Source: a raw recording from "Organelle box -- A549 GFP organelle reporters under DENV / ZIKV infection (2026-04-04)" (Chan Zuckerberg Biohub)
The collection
Live A549 human lung adenocarcinoma cells, each well carrying one GFP-tagged organelle marker, were imaged in 3D every 6 h under three conditions: uninfected, dengue virus or Zika virus. The GOLGA2 marker has two wells per condition and 18 fields per condition; fields of one well may overlap and are not independent replicates.
This movie: one field from a dengue-infected well. Left, GFP-tagged GOLGA2, a Golgi marker, as a maximum projection that may not span the cells' whole depth, reduced in size and shown with gamma 0.7; the brightest parts can saturate. Right, label-free phase reconstructed from brightfield, one plane. Scale 0.352 µm per pixel. Five frames at 0, 6, 12, 18 and 24 h after the first; filming began a few hours after virus was added (exact delay and dose not given). No channel reports which cells are infected, and cells can move, divide or detach unseen between frames. Contrast is fixed; bleaching, drift and focus are uncorrected. Nobody chose this field for what it shows, so it may be uneventful.

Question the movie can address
Over 24 h in a dengue-infected well, do the Golgi marker's shape, position or brightness, or the cells' number and appearance, change, and does any change differ from uninfected wells?

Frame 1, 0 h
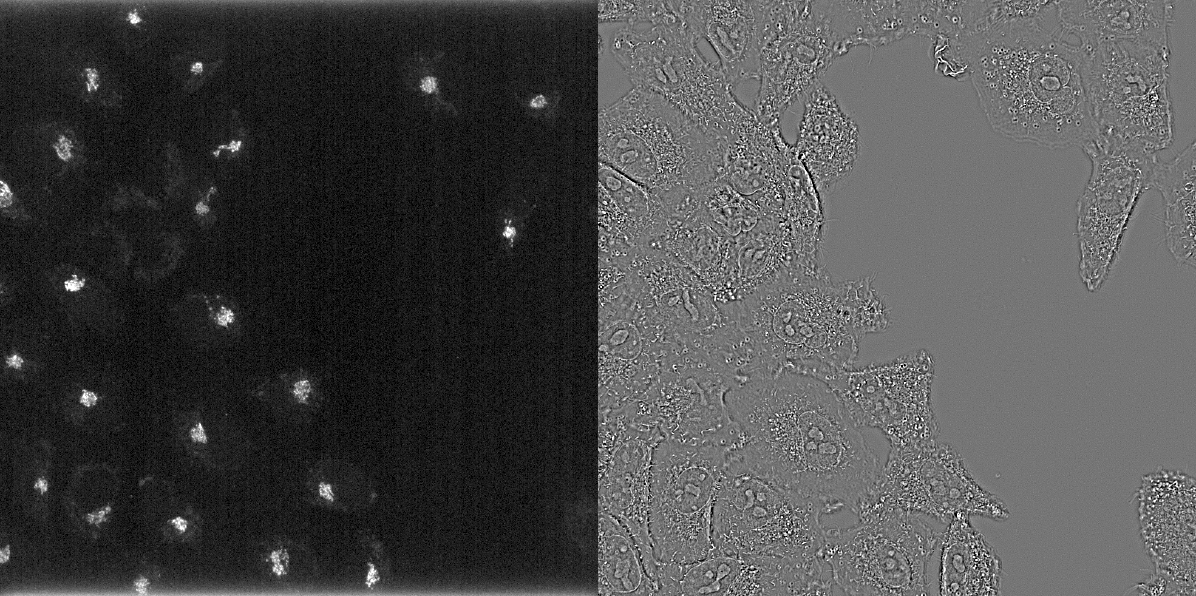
These A549 lung epithelial cells carry GFP on GOLGA2 (GM130), a matrix protein on the cytoplasmic face of the cis-Golgi, where cargo arrives from the ER. In other work, GOLGA2 helps tether incoming vesicles and link stacks into a ribbon, while dynein gathers those stacks along microtubules near the centrosome. Dengue depends on this route: its RNA replicates on remodelled ER membranes, particles bud into the ER, and they then pass through the Golgi, where glycans are processed and furin cleaves prM in the trans-Golgi network. The experiment asks whether that burden alters Golgi organisation or cell survival.

For now the secretory system looks orderly. Most labelled cells hold one compact, finely knotted GOLGA2 cluster, as expected for a ribbon gathered beside the nucleus; a few extend short tails or scattered puncta, which could be ordinary ribbon remodelling or transport intermediates. Some cells show only faint haze, partly outlining nuclei, probably from low expression or a dispersed Golgi. Phase shows spread, granular cells with clear nuclei and nucleoli, forming a sheet with a large open space to migrate or grow into. There is no widespread rounding or detachment, but with no infection reporter, early infection could be present without a visible effect.

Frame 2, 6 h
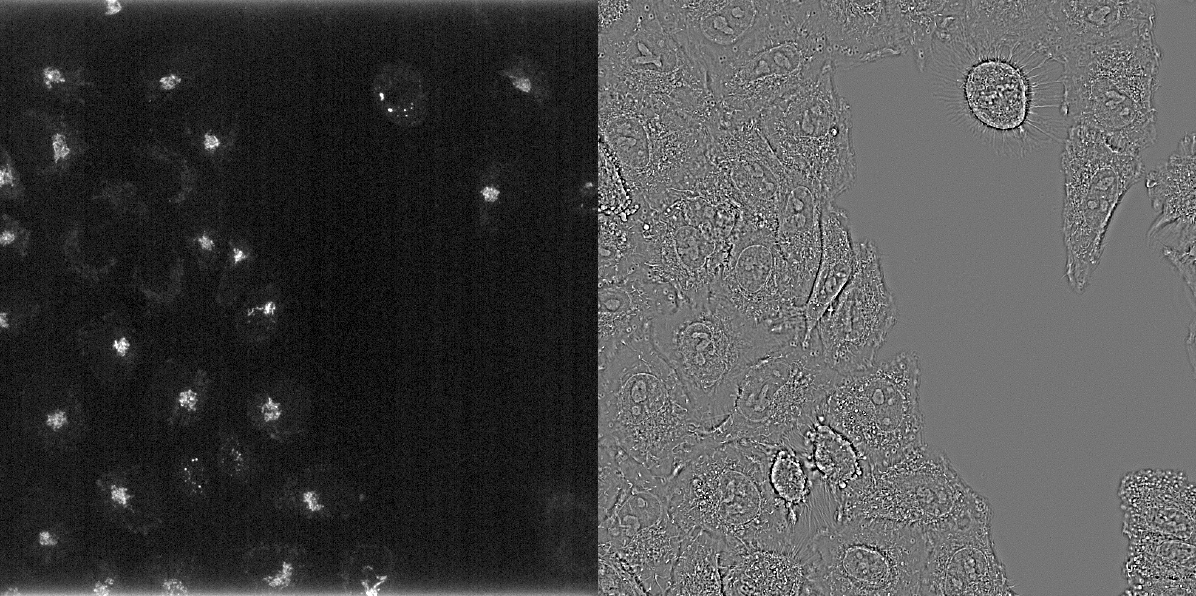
At least one cell has entered mitosis and another seems to have just completed it, and these cells account for the clearest Golgi change. Beside the open space, a rounded cell, probably the broad, spread one seen there earlier, stays anchored by radiating retraction fibres; its compact GOLGA2 cluster has given way to a few bright puncta in cytoplasmic haze. Deeper in the sheet, two small, adjacent, partly rounded cells, blebbing at their edges and still on fibres, both carry scattered puncta, as expected of daughters that have not yet rebuilt a ribbon.

In other work, CDK1 phosphorylates GM130 at mitotic entry, which favours binding of importin-α in place of the vesicle tether p115, so vesicle fusion falls and the Golgi breaks up and can be shared out (PMC6754406); dephosphorylation then allows reassembly. Dengue-induced fragmentation or early death could also scatter the marker, but rounding on fibres and a matched pair favour division, and similar doublets with scattered puncta appear in uninfected wells. Most other labelled cells keep compact juxtanuclear Golgi, so no general viral effect is visible yet.

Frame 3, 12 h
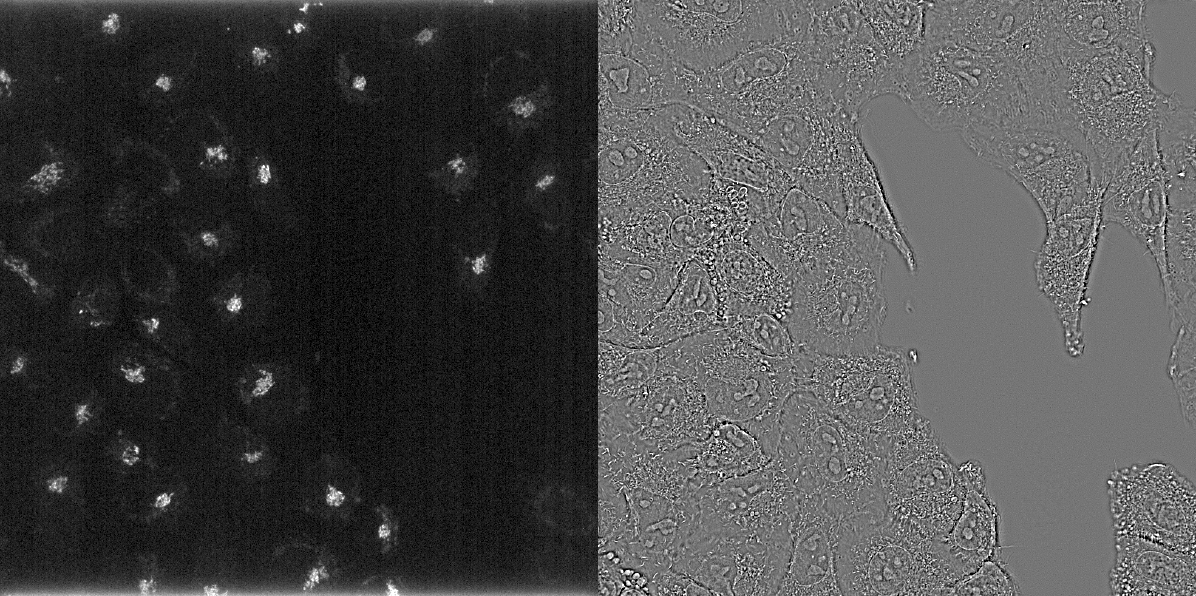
The cells that were dividing appear to have finished, and their Golgi have probably been rebuilt. The rounded cell beside the open space is gone; spread cells with compact GOLGA2 clusters now occupy that site, so they probably include its daughters. Where the small pair carried scattered puncta, every clearly labelled cell now holds a knotted cluster. Six hours is ample for mitotic Golgi reassembly, so this supports division over viral fragmentation, although identities cannot be traced across the gap.

The sheet is also closing its opening: the cell-free area falls from about 31% to 23% of the field as the narrow band that already joined its two sides broadens, and other cells send tapered protrusions into the space, showing that adhesion and motility remain intact. Deeper in the sheet, one cell has only a few GOLGA2 fragments and another an elongated, looser ribbon. Recent division, cell shape or infection could explain either. Several neighbours look more granular in phase, perhaps from vesicles or stress, but compact Golgi still predominate and no widespread cell loss is visible.

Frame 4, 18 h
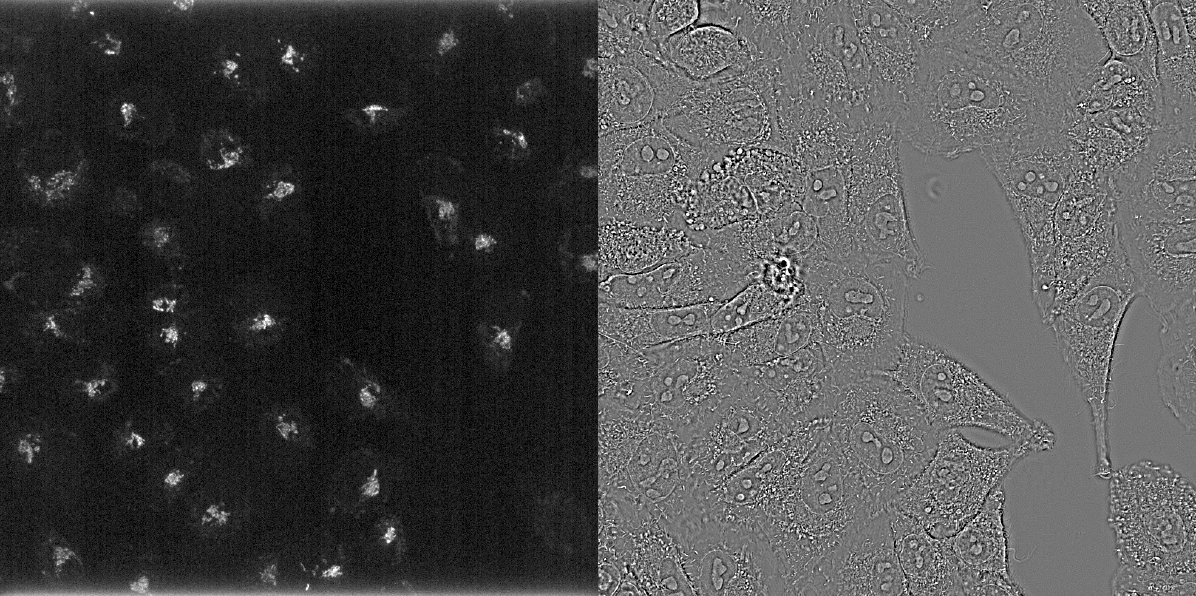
The Golgi ribbons are now loosening across the labelled cells, the first change in this field that is not confined to dividing or odd individuals. Clusters still sit beside the nucleus, but about half have become open, lobed or netlike, against just over a quarter at each earlier time. Fields from both dengue wells shift this way by now, whereas three from the two uninfected wells, crowding over the same hours, keep compact knots. That points toward infection rather than crowding or light exposure alone, though nothing here shows which cells are infected. In other cell lines, dengue spreads GM130 in a Golgi stress response (PMC8648732), a possible cause here.

At least one cell also appears to be dying, among the neighbours that looked granular at 12 h. A small, condensed, highly refractile body lies in that patch, near a cell crowded with large vacuoles or blebs; neither shows a clear GOLGA2 cluster, but they may have expressed little marker before. Dengue can cause apoptosis, yet an apoptotic-looking body also appears in an uninfected well.

The sheet keeps closing its opening: one edge cell has extended a broad process into it, and across the gap a cell stretches a long, thin process to the isolated group, so adhesion and motility persist.

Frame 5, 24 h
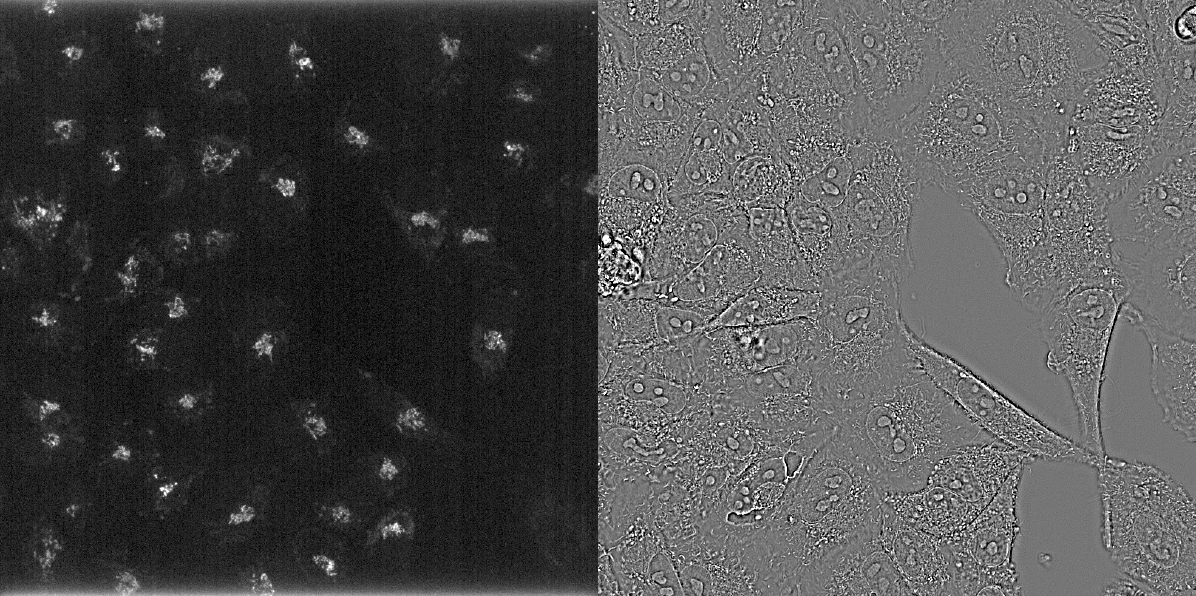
The Golgi loosening persists while the sheet absorbs local cell loss and bridges its gap. About half of the GOLGA2 clusters remain open or netlike, yet most stay juxtanuclear, so the ribbon is unpacking rather than dispersing or collapsing. Uninfected fields at this time still hold compact knots, so the change goes with the dengue wells, although without an infection marker it cannot be tied to infected cells.

The condensed body and the heavily vacuolated cell seen at 18 h are no longer recognisable there, and flat neighbours with intact nuclei occupy most of that patch. The dying cell probably detached or was cleared; the vacuolated one could have died, moved or recovered. A few refractile granules remain, and another strongly vacuolated, refractile cell lies nearby, cut by the border of the view. The cell next to it, probably one whose Golgi was already a broad net at 18 h, now carries coarse GOLGA2 puncta, possibly stress or infection progressing toward fragmentation. Vacuolated or refractile cells are also commoner in other dengue fields than in uninfected ones.

At the opening, the edge cell has stretched into a spindle that meets the isolated group and the long process already there. Its Golgi still lies ahead of the nucleus, which in other migrating cells helps direct secretion forward.

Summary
The cis-Golgi of these A549 cells loosens late in a dengue-exposed well while the sheet keeps dividing and spreading. GOLGA2 marks the cis-Golgi, where ER cargo arrives and where, in other work, new dengue particles pass on their way out. At 0 h most labelled cells hold one compact juxtanuclear cluster. At 6 h a rounded cell on retraction fibres and an adjacent small pair carry scattered GOLGA2 puncta, probably from mitotic Golgi disassembly. By 12 h flat cells with compact clusters occupy those sites, consistent with division and reassembly, and a patch of cells has become granular. At 18 h that patch contains a condensed, probably dying body and a vacuolated cell, and about half of the Golgi clusters have opened into lobes or nets. The loosening persists at 24 h, but most Golgi stay beside the nucleus. The sheet meanwhile grows into its opening, which shrinks from about a third to a tenth of the field, and two edge cells reach an isolated group.

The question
The movie answers partly, and more so beside controls. Labelled Golgi rise from about 24 to about 40, so cell gain by division or entry outweighs visible loss. Position changes little, but shape does: median compactness (cluster area over its convex outline) falls from 0.82 at 0 h to 0.70–0.72 at 18–24 h. Two other dengue fields, one from a second well, fall from 0.82–0.89 to 0.68–0.73 by 24 h; three fields from two uninfected wells stay at 0.85–0.87. Peak brightness and total signal per cluster also fall in the uninfected fields, so dimming is not specific to dengue; bleaching, focus or saturation may contribute. The 6 h scattering is best explained by division, which looks similar without virus. Vacuolated or refractile cells affect few cells here but are commoner in the dengue fields at 24 h than in the uninfected ones. With two wells per condition and no infection marker, this is an association, not proof that infected cells are the altered ones.

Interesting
1. Golgi loosening appears at 18 h and not in uninfected fields that become equally crowded under the same imaging, so density or exposure alone is an unlikely cause. In other cell lines, dengue spreads GM130, and its secreted protein NS1 alone does so (PMC8648732); a similar Golgi stress response is my guess here. I am fairly confident of the difference, less of its cause. Staining the same cells for NS1 or NS3 after unsaturated 3D imaging would test it.

2. Both cells bridging the opening hold their Golgi on the process side of the nucleus, at 18 and 24 h. This could direct secretion toward the bridge, or simply reflect nuclear position in a narrow cell. The position is fairly clear; its function is a guess. Frequent imaging with a centrosome marker and nocodazole would test it.

3. Nucleoli look rounder and more prominent in many cells at 18–24 h than at 0 h. This might reflect altered ribosome production or stress, but the phase image is one plane, focus could explain it, and comparison with uninfected fields was inconclusive. Confidence is low; refocused phase stacks, fibrillarin staining and nascent-RNA labelling would test it.

